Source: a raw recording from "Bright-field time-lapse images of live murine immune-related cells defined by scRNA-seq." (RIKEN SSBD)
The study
The depositors filmed single live mouse cells in bright field, then isolated each with an automated cell picker and profiled it by single-cell RNA sequencing, which gave its type. One set covers three cell lines (T cell, leukemia, hematopoietic progenitor); the other covers primary blood CD4+ T, CD8+ T and B cells.

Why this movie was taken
It is one of many recordings in a collection pairing label-free movies with sequencing-defined cell types, and was not chosen for any event. It shows one cell typed as the leukemia line; the lines were apparently imaged as a mixture (inferred from the file name). No treatment, stimulus or control is recorded; medium, temperature and substrate are unknown. Greyscale transmitted light, 20x objective, one focal plane: brightness is optical contrast and depends on focus, not a reporter. 30 frames, 1 min apart, 0 to 29 min. The field is 32 x 32 µm, enlarged 4x to 0.08 µm per pixel, with fixed contrast and no averaging. The crop appears to be re-centred on the cell in each frame (inferred), so travel across the dish cannot be read. No structure is labelled.

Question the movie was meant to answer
What do this cell's outline, internal texture and orientation look like over 29 min, and do they change?

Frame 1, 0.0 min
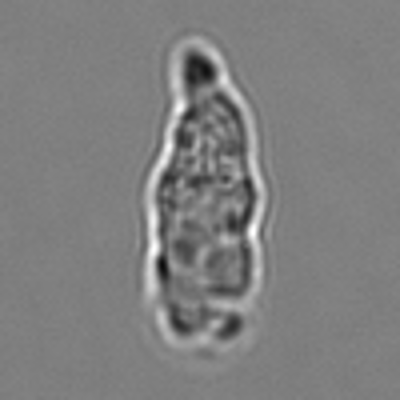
The subject is one mouse leukemia-line cell, unstimulated as far as recorded and identified afterwards by its transcriptome. Such a cell has a large nucleus, a thin rim of cytoplasm packed with mitochondria and vesicles, and an actomyosin cortex under the membrane. In leukocytes generally, even cortical tension rounds the cell, whereas actin assembly at one end and myosin contraction at the other draw it out and drive amoeboid crawling. Without labels, the movie can test whether this cell holds its shape and axis over half an hour, but not which proteins are responsible.

At the start the cell is strongly polarised, about 24 µm long and 8 µm wide, so its cortex must be working unevenly. One end tapers to a compact, dense knob. The opposite end is broad and carries two small lobes set off by a cleft, perhaps blebs or short protrusions. Coarse granules, probably organelles, crowd the half near the knob; the broader half is smoother and holds rounded bodies that could be nucleoli, nuclear lobes or vacuoles. Shallow waists along the sides suggest local cortical contraction. The continuous outline argues against lysis. The knob could be a uropod (a contracted rear) or a leading tip; one frame cannot tell.

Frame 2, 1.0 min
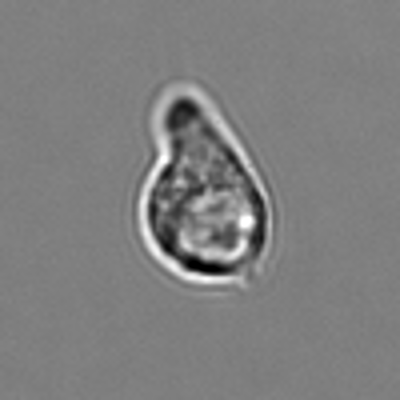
The cell has shortened by about a third within a minute, from roughly 24 to 16 µm, mainly because its knob end has caught up with the rest. Against the faint fixed texture of the background, the knob has advanced about 9 µm toward the broad end, while the broad end has itself crept about 2 µm forward. The knob is therefore trailing, and this shortening is retraction of the rear, not recoil of the front. In neutrophils, RhoA-driven myosin contraction retracts the uropod [PMC3808352]; similar contraction, with release of rear adhesion, probably acted here. The body has widened only to about 10 µm and its projected area has fallen by about a third, so the cell has probably thickened away from the dish rather than lost volume; the darker rim fits that, though a focus change could add to it.

The two lobes at the broad end are gone, replaced by a smooth, rounded contour with a small wisp at one corner, perhaps a remnant protrusion. A very faint thread seems to run back from the knob, possibly a retraction fibre. A dense knob that trails and keeps its shape fits a uropod, without proving it. Granules still lie toward the knob, while the broad end holds a bright-edged compartment, possibly the nucleus, and a new refractile spot, perhaps a vesicle or droplet.

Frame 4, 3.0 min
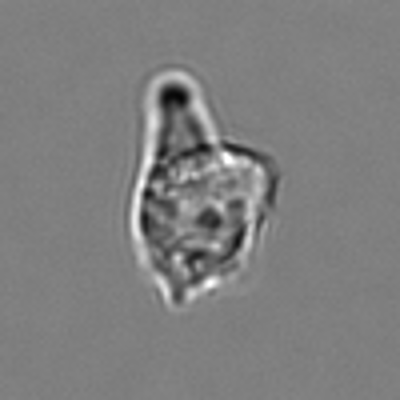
The cell is protruding again, but it moves the active site within about a minute. By 2 min the body has lengthened to about 18 µm: the broad end has advanced about 5 µm and spread into a ragged, low-contrast margin, probably a thin actin-driven sheet or ruffle, while the knob has followed by about 3 µm. By 3 min forward movement has paused and that margin has drawn in to a short point, while a new lobe bulges from one flank near the base of the knob, widening the body to about 11 µm. Local actin assembly could push it out, or cortical pressure could inflate a bleb; its angular, thin-looking edge slightly favours actin.

The knob again persists and trails while protrusion shifts around it, strengthening the uropod reading. It now sits on a smooth neck about 4 µm wide, with the granules packed at its base, so contraction there has probably squeezed organelles into the body. A dark body about 2 µm across mid-cell could be a nucleolus or a vacuole.

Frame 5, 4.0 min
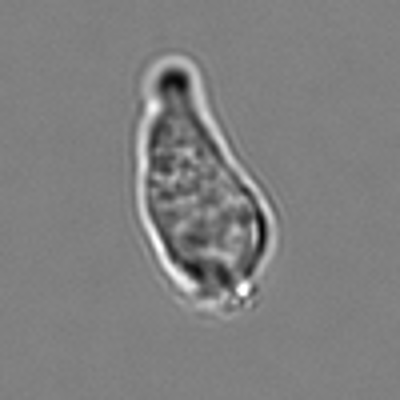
The cell has withdrawn the side lobe and resumed crawling along its long axis, moving about 9 µm toward the broad end within a minute against the background texture. The flank beside the knob is now one smooth slope, and the widest part of the body has shifted toward the broad end. The front has advanced about 10 µm and the knob about 8 µm, so the cell is slightly longer, about 21 µm, and narrower. Cortical tension probably pulled the lobe in and pushed cytoplasm forward, though a fast loss like this fits either a retracting bleb or a collapsing actin sheet.

The broad end has lost its point and opened into a faint, ragged margin with a very refractile spot at one corner. This is probably a thin new protrusion, with a vesicle or membrane fold at its base. Protrusion has thus returned opposite the knob, which trails unchanged and again fits a uropod.

The granules are less tightly packed at the neck, so the squeeze there may have eased. The dark mid-cell body is now only a diffuse patch, perhaps out of focus, and its identity stays open.

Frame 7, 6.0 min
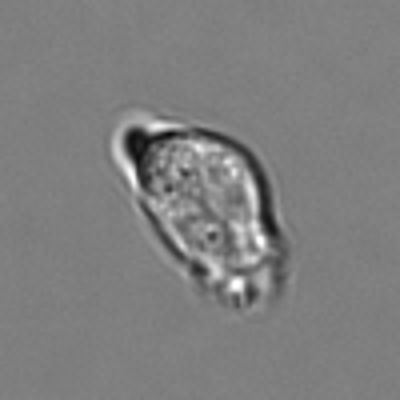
The cell has crawled on and then slipped back toward its tail, an abrupt reversal that leaves its body pressed against the knob. By 5 min it had moved about 8 µm further toward the broad end, which formed a blunt foot bulging to one side, while a short neck still held the knob off the granular body. By 6 min the whole cell had shifted about 15 µm back, roughly along its tail axis, and the knob sits almost directly on a rounded shoulder, its neck absorbed. Loss of grip at the front followed by elastic pull from a rear attachment would explain this. The movement is judged against the background texture, so a stage jump could mimic it, although the match to the tail's direction argues otherwise.

The long axis is tilted roughly 20° from its 4 min direction, toward the foot's side. The turn came with the backward slip, so passive swinging about the tail is at least as likely as steering by the front. The foot has given way to a faint, ragged margin with a refractile spot beyond a curved inner boundary. Fine granules fill the knob-side half, and a ring-like body with a dark centre, a vacuole or nucleolus, lies nearer the front; a focus shift may have sharpened both.

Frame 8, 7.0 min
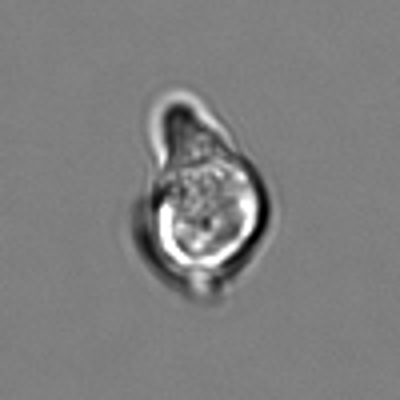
The cell has rounded its main body while its knob end has become a broad cone, so cortical tension is now dividing it into two compartments. The knob has stayed within about 1 µm of its place against the background, while the front has drawn back about 4 µm, so the body has contracted around a fixed tail. It has become nearly circular, about 9 µm across, with a thick refractile rim that suggests it stands taller, although a focus change could exaggerate this. The cone is about 5 µm long and holds some granules, so cytoplasm and organelles have probably moved into it. The dark arc across its base could be a contractile constriction or simply the edge of the taller body; a similar arc crossed the neck at 5 min, when the body was still long.

At the opposite end, only a short stub remains beyond the rim, and a faint flange along one flank may be a thin sheet. The axis has swung by roughly 25° about the nearly stationary knob, without a large front, which makes pivoting about a rear attachment more plausible than steering. The neck was not permanently absorbed at 6 min. A fixed, organelle-bearing cone fits an adherent uropod. The dark-centred body persists.

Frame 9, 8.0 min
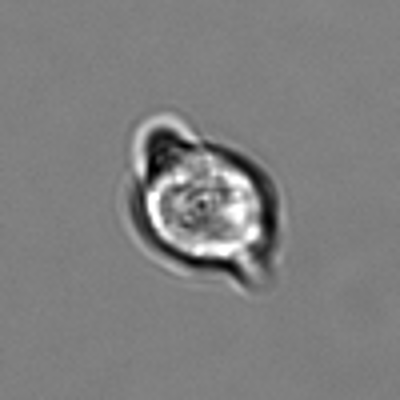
The cell has moved its body about 3 µm onto the cone, so the division into two compartments at 7 min was brief. The knob itself has shifted less than 1 µm against the background. The knob-end projection has shortened from about 5 to 3 µm and is a compact, dense cap again. The dark arc across its base is gone, and granular cytoplasm runs into the body on one side, which weakens the idea of a lasting contractile constriction. Cortical tension probably returned the cone's contents to the body, which has broadened slightly. A knob that stays put while the body closes on it behaves as an attached rear, not a new leading protrusion.

Opposite, the stub has become a narrow, tapered process 2–3 µm long, either a small protrusion or an adhesive tether under tension. Both ends have swung the same way, turning the axis by about 25°, so the cell probably pivoted about its fixed knob, though regrowth of the stub at a new site is possible. The flank flange has merged into the rim. The dark-centred body is now central and ringed; the rings may be diffraction around a small, dense organelle.

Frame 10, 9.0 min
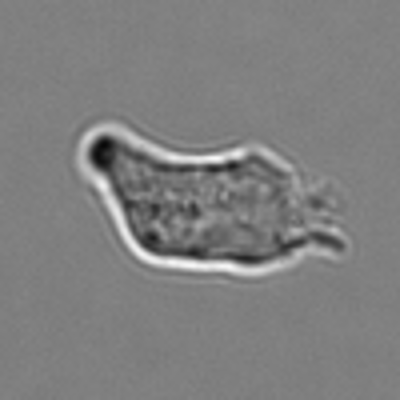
The cell has ended its rounded phase by stretching and flattening, so its cortical tension has probably eased overall while protrusion resumed at the broad end. Within a minute it has lengthened from about 16 to 22 µm. The front has advanced about 7 µm while the knob has not moved forward, so this is true protrusion from a held rear. The projected area has grown by more than a third and the thick refractile rim has given way to a thin outline, which fits a lower, more spread cell, though focus may contribute.

The end opposite the knob now carries a faint, ragged fringe, probably a thin actin sheet or ruffles, beside a dense finger 3–4 µm long. The finger could be a folded sheet edge, or the earlier stub stretched as a tether.

The knob is compact again and the long axis has turned by roughly 30°. One flank is concave and the other bulges beside the knob, suggesting uneven tension. Renewed protrusion opposite a held knob supports a uropod. Granules again crowd the knob-side half, while the central ringed body is no longer recognisable, which favours an optical origin for its rings.

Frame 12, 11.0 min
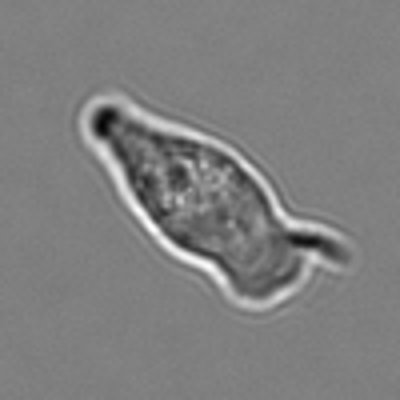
The cell has split its front, gathering one protrusion into a finger while swelling a second lobe beside it, and has begun to travel again. At 10 min the fringe and earlier finger have given way to a rough, refractile ridge along one front corner, probably ruffles or a folded actin sheet, while the other corner rounds out. By 11 min that ridge is gone and a dense process about 5 µm long leaves the same side, perhaps the collapsed, rolled-up sheet. The 9 min finger was not visible in between, which weakens the idea of a lasting tether.

The new lobe is smooth, nearly granule-free and set off by a waist, fitting a pressure-driven bleb, though a broad actin-filled front is also possible. Its curved inner line could be old cortex, a nuclear edge or diffraction.

Between 10 and 11 min the front has advanced about 11 µm and the knob about 6 µm against the background, so the cell lengthens as it moves. The body's axis has turned about 20° toward this lobe while the knob persists behind, so steering by the front regains some support over passive pivoting. The neck, narrow at 10 min, has widened into a taper, so contraction there probably eased. Granules remain knob-side.

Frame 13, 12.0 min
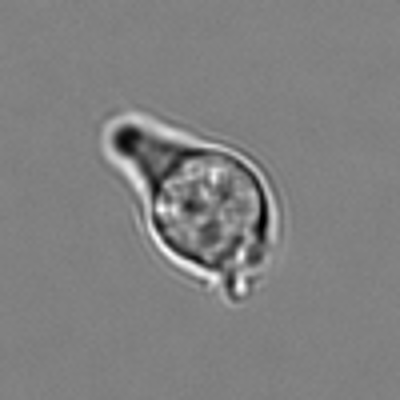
The cell has pulled its rear in, drawing itself together into a nearly spherical body within a minute while still travelling forward. The knob has advanced about 13 µm against the background, about twice as far as the front, which has gained roughly 6 µm. As at 1 min, the shortening is therefore mostly a trailing end catching up, probably by actomyosin contraction after rear adhesion let go. Overall length falls from about 24 to 17 µm as the smooth lobe and the finger are absorbed, leaving a small refractile cluster 2–3 µm across, perhaps crumpled membrane, small blebs or collapsed ruffles. The rounded body, about 9 µm across with a dark rim, probably stands taller; focus may exaggerate this.

The knob end is not absorbed: a cone about 5 µm long and a dark arc across its base recreate the 7 min shape. This cone looks almost granule-free, while granular texture fills the body, so contraction may have pushed organelles out of it. The arc returns with rounding, as the edge of a taller body would, but a similar arc crossed the neck of an elongated body at 5 min, so its origin stays open. The axis barely turns, so polarity survives this reshaping, again fitting a uropod.

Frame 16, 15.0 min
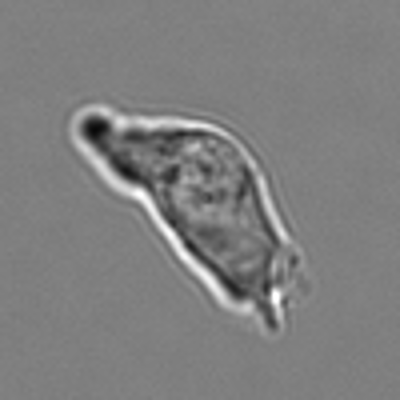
The cell has rebuilt its front in about three minutes, first broadly and then by committing to one side of it. At 13 min the end opposite the knob carries a wide, rough fringe of refractile folds, probably actin-driven ruffles, offset to one side. By 14 min this has become a blunt, two-cornered front, making the cell nearly trapezoidal. Through both minutes the knob stays nearly in place, slipping back less than 2 µm each minute, with a very faint thread behind it, perhaps a retraction fibre holding the rear. By 15 min one corner has been drawn back into a smooth shoulder, while the other has pushed the front about 8 µm ahead and extended the cell to about 23 µm, ending in a ragged margin and a finger 2-3 µm long. Rival protrusions probably compete for actin and membrane, with cortical tension reclaiming the loser.

The front swings aside and then returns near its 12 min direction while the knob stays behind, so steering here comes from the front, and the knob again fits a uropod. The arc across the cone vanished as the body flattened, which fits an optical edge.

The knob-side mottling now lies partly within a rounded, dark-edged region about 7 µm across, so some of what I called granules may be nuclear texture.

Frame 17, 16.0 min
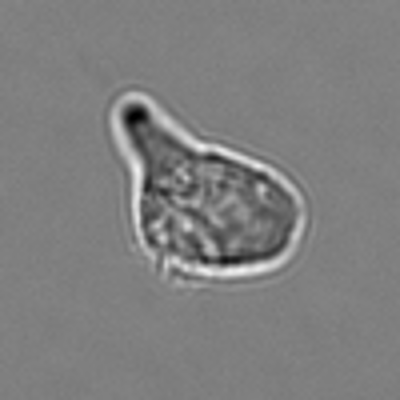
The cell has retracted its rear again and replaced its front, shortening from about 23 to 17 µm within a minute while moving forward. Against the background, the knob has advanced about 13 µm and the cell's centre about 11 µm, so the shortening is once more the trailing end catching up. The former finger and ragged margin have collapsed, and compaction is incomplete: the body is pear-shaped, about 10 µm wide, with a smooth, thick-rimmed lobe bulging beside the former front. Cortical contraction probably raised internal pressure and drove cytoplasm, perhaps the nucleus too, into this lobe; its smooth edge favours pressure over actin-driven ruffling.

A small cluster of refractile folds now sits on the flank across from the lobe, probably the remains of the collapsed finger and ragged margin, though a new small ruffle is possible. A very faint thread trails from the knob, probably a retraction fibre.

Bright granules crowd the corner beside these folds, separated from the smoother lobe by a dark oblique line, perhaps a nuclear edge. The rounded region seen at 15 min is no longer distinct, so its nuclear identity remains unconfirmed; a focus shift may contribute. The knob persists on a nearly granule-free cone and trails, again fitting a uropod.

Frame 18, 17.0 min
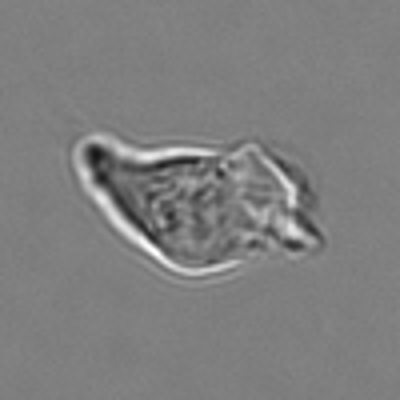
The cell has converted its smooth lobe into a new front, so the loss of the earlier front moved the site of protrusion instead of ending it. Within a minute the thick rim at the lobe's end has been replaced by a thin, angular margin with fine internal lines, ending at one corner in a dense, refractile process about 3 µm long. Actin has probably assembled there into a folded sheet or ruffles. In other amoeboid cells pressure can open a bleb that actin then fills; that order fits here but is not proven. The folds left on the opposite flank are gone.

The cell is again about 20 µm long, and its axis has turned roughly 25° toward the former lobe's side. The body has swung about 5 µm, mostly sideways, while the knob has slipped back only about 2 µm, toward the faint thread that still runs behind it. This fits front-led steering around a tethered rear; passive pivoting could contribute.

The rear cone has broadened into a granule-free wedge and the knob looks less compact, so contraction there may have eased, or focus shifted. The dark oblique line has vanished, weakening its reading as a nuclear edge.

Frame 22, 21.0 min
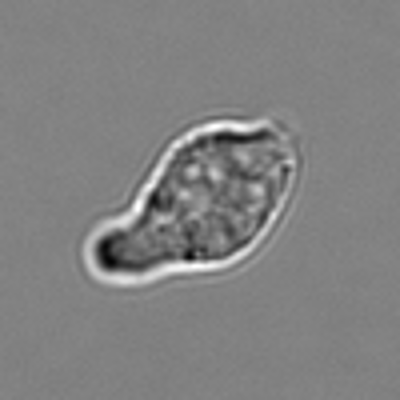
The cell has slipped back toward its tail, split its front into two competing protrusions and, by eliminating one, turned its long axis by roughly 50°. Between 17 and 18 min the whole cell shifted about 17 µm backward against the background, close to the direction of the earlier thread, which is no longer visible. Recoil of a stretched rear tether after the front lost its grip would explain this, though a stage jump is not excluded. At 18 min a thin, rough-edged fan about 14 µm wide spread opposite the knob, probably a branched-actin sheet. By 19 min faint sheets remained on two opposite sides, with a smoother margin between them, so protrusion had probably stopped in the middle. By 20 min one had become a thick arm with a blurred tip, probably lifted off the dish, and the other a shorter, thinner lobe. The lobe disappeared within the next minute as the cell moved about 15 µm toward the arm's side. In neutrophils, membrane tension limits secondary fronts [PMC4900667]; that would fit here.

The winning side now ends bluntly in a pear-shaped cell about 19 µm long. Its dense-capped tail, 4–5 µm wide, is probably the old knob plus cytoplasm recovered from the lobe, though the lobe's remnant could have formed it. The knob's presence throughout the split supports a uropod and front-led steering.

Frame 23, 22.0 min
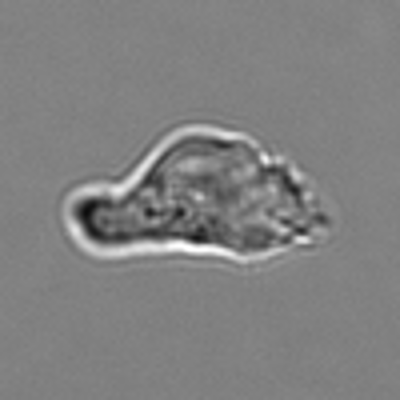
The cell has re-formed an active front opposite its dense-capped tail, so the blunt end at 21 min was a brief pause. It has lengthened from about 19 to 21 µm, and the smooth front contour has given way to a ragged margin with refractile folds. These are probably actin-driven ruffles, densest at the one corner that now reaches furthest.

The axis has turned about 30° toward that corner. The tail has realigned too, so the cell may have pivoted as a unit as well as steered from the front.

The tail remains a blunt cylinder about 4 µm wide, so it is behaving as the rear, although its origin is still unresolved. One flank bulges while the other is nearly straight, which suggests uneven cortical tension or a nucleus pressed to one side. Two dark granules lie in line at the tail's base, perhaps organelles held in the narrowing. The bright mottling has faded into a smoother body, but a focus shift could explain that.

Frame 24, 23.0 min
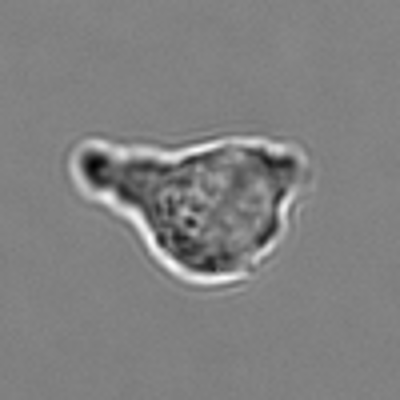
The cell has drawn its tail forward and smoothed its ruffled front, shortening from about 21 to 19 µm while it travels. Against the background, the tail has advanced about 6 µm along the axis and the front about 4 µm, so the shortening is again mostly rear retraction. The refractile folds have given way to a mostly smooth, dark-edged contour, leaving a small blunt horn at the corner opposite the one that reached furthest. Cortical tension probably took up the ruffles as the cell moved on, and the horn is either a remnant or a new protrusion.

The body's bulge has also switched flanks, along with the leading corner and the tail's offset, so the outline nearly mirrors the last one. Uneven contraction could have pushed cytoplasm across, but the cell could instead have rolled about its long axis.

The blunt tail has tightened into a compact cap about 3 µm across on a tapering wedge, again resembling the old knob and favouring a persistent uropod. Dark granules now crowd the tail side and bulging flank, while the front half is smoother, perhaps because the nucleus lies there. Focus may sharpen this contrast.

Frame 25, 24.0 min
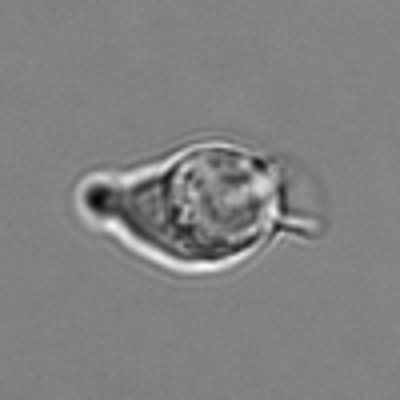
The cell has moved about 8 µm forward and put out a thin sheet while the thick body behind it rounds up, so spreading and contraction are now happening at the same time in different places. A very faint fan, about 6 µm wide and reaching 3–4 µm beyond the body, has spread opposite the knob, probably as branched actin in a layer too thin to hold organelles. A refractile finger 3 µm long borders one side, perhaps the sheet's folded edge or a stiffer actin bundle. The 23 min horn has shrunk to a dark spot at the other side.

Meanwhile the thick body has shortened from about 19 to 16 µm, and its one-sided bulge has evened out, which fits cortical tension redistributing cytoplasm, though rolling could contribute. The dark arc has returned across the base of the wedge as the body rounds, either as the edge of a taller body or as a real boundary. Granules line its body side, leaving the wedge fairly clear. The tightened knob has advanced as far as the body and still lies opposite the sheet, as expected for a trailing uropod.

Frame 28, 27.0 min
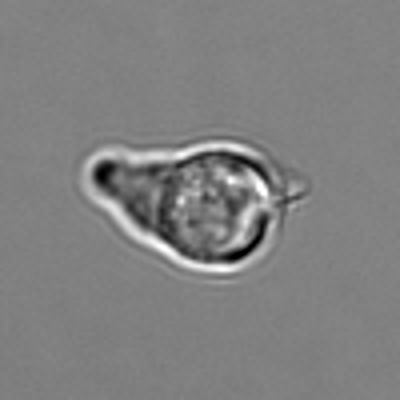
The cell has run another cycle of spreading and contraction, moving its front from one side to the other before losing it. At 25 min it stretched to about 21 µm, and the faint fan gave way to a slanting front edged by refractile folds, probably ruffled actin, ending in a point on one side; the knob slipped back about 4 µm. By 26 min the knob had advanced about 7 µm, that corner was smooth and thick-rimmed, and a ragged lobe with a short finger stood at the opposite corner. Actin assembly probably switched sides as cortical tension reclaimed the first corner, although pivoting could contribute.

By 27 min the body is nearly round, about 9 µm across, with only a 2–3 µm refractile tuft left in front, probably collapsed membrane. The knob has stayed within about 0.5 µm of its place, so this is a true collapse of the front onto a held rear. The shape resembles 12 min, when the tail moved instead, so similar rounding can come from either end.

The tail broadened and tightened again but never disappeared, fitting a persistent uropod. Bright granules stay just on the body side of its fairly clear wedge throughout, and a fainter boundary remains there even at 25 min in the stretched cell, so it may partly reflect organelle exclusion.

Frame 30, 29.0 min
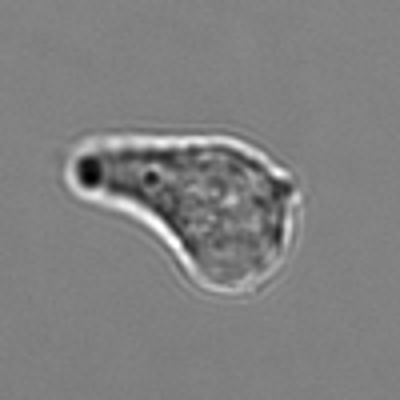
The cell has slipped back toward its tail, spread, and then advanced again while moving its protrusion from one flank to the other, so the movie ends mid-turn. By 28 min it had shifted about 13 µm backward along its axis against the background, its third such slip, again as a rear tether would pull it, though a stage jump is possible. The round body had flattened to about 19 µm long. Ragged folds, probably actin ruffles, lined one flank, and the front tapered to a point. By 29 min the cell has regained about 7 µm, the folded flank is smooth, a dark nub has replaced the point, and a broad, thin-rimmed lobe bulges from the opposite flank. It may be an actin-filled front or pressure-driven cytoplasm. The cell bends toward it while the tail barely turns, which favours front-led steering over whole-cell pivoting here.

The knob changes from hooked to compact but persists. A dark granule about 1 µm across stays roughly 5 µm from it, inside the narrowing, so organelle exclusion from the tail is incomplete. The sharp arc vanished on flattening.

Over 29 min, outline and axis change minute by minute, yet knob-to-front polarity largely lasts. The cell ends about 46 µm from its start after crawling mostly knob-last, which strongly supports a uropod.

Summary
This unstimulated leukemia-line cell behaves like a polarised amoeboid leukocyte: a long-lived dense knob trails as its rear, probably a contractile uropod, while the opposite end repeatedly builds and loses protrusions. In other leukocytes, actin assembly pushes out the front and actomyosin contraction retracts the rear; here both are inferred from shape and movement. The crop follows the cell, but the faint fixed background texture gives its travel: it moved mostly knob-last, up to 8–11 µm per minute in its faster steps, and ended about 46 µm from its start. At 1, 12 and 16 min it shortened abruptly because the tail caught up with an advancing front; at 7 and 27 min it rounded because the front drew back onto a nearly stationary knob. Three times (5–6, 17–18 and 27–28 min) the whole cell slipped 13–17 µm back roughly along its tail axis, perhaps pulled by a rear tether. The front appeared as ragged folds, fingers, thin sheets or smooth lobes, often changing within a minute. A lobe swollen at 16 min became the new front at 17 min, and a divided front at 19–20 min resolved by losing one side. The long axis turned by roughly 70–90° overall by 22–29 min, through both front-led steering and pivoting about the knob. The tail broadened at 21–22 min, then tightened again.

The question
The movie answers the descriptive question clearly for outline and orientation, but only partly for internal texture. The outline changes minute by minute, from elongated (0 min) to nearly round with a cone (7, 12 min), one-sided and ruffled (22 min) and bent (29 min). Orientation also changes, while knob-to-front polarity largely lasts; the tail's continuity is least certain at 20–22 min. Granules often lie toward the tail, leaving its tip fairly clear, but texture varies with cell thickness and focus, so nucleus, nucleoli and vacuoles cannot be told apart. This behaviour is not uniform in the line: of three other cells given the same type, one kept a knobbed tail throughout and moved several µm per minute, one became nearly round and stayed almost in place, and one was irregular with a knob only at times. If the background texture belongs to the optics and not the dish, stage movement would add error to the travel.

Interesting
First, the tail outlasts every front and trails during travel, even through near-rounding at 12 and 27 min. It may hold a stable rear identity that biases where new fronts form. I am fairly confident it is the rear; live labelling of ezrin/moesin, which help form the leukocyte uropod [PMC7073024], would test whether it is a true uropod.

Second, the backward slips follow the tail axis, and very faint threads trail from the knob at 13–14 and 16–17 min. A stretched membrane tether may pull the cell back when its front loses grip. My confidence is moderate to low, since a stage jump could mimic a slip; membrane labelling with fixed reference beads would decide.

Third, the lobe at 16 min became a ragged front at 17 min. Contraction may relocate protrusion by opening a pressure-driven bleb that actin then fills. My confidence is low, from one event at one-minute sampling. Imaging F-actin and membrane every few seconds, with and without myosin II or Arp2/3 inhibition, would reveal the order.

Fourth, the tail wedge is often nearly granule-free, yet a dark granule about 1 µm across lies inside it at 29 min. Dense cortex or narrowing may exclude most organelles incompletely; three-dimensional imaging of organelles would test it.

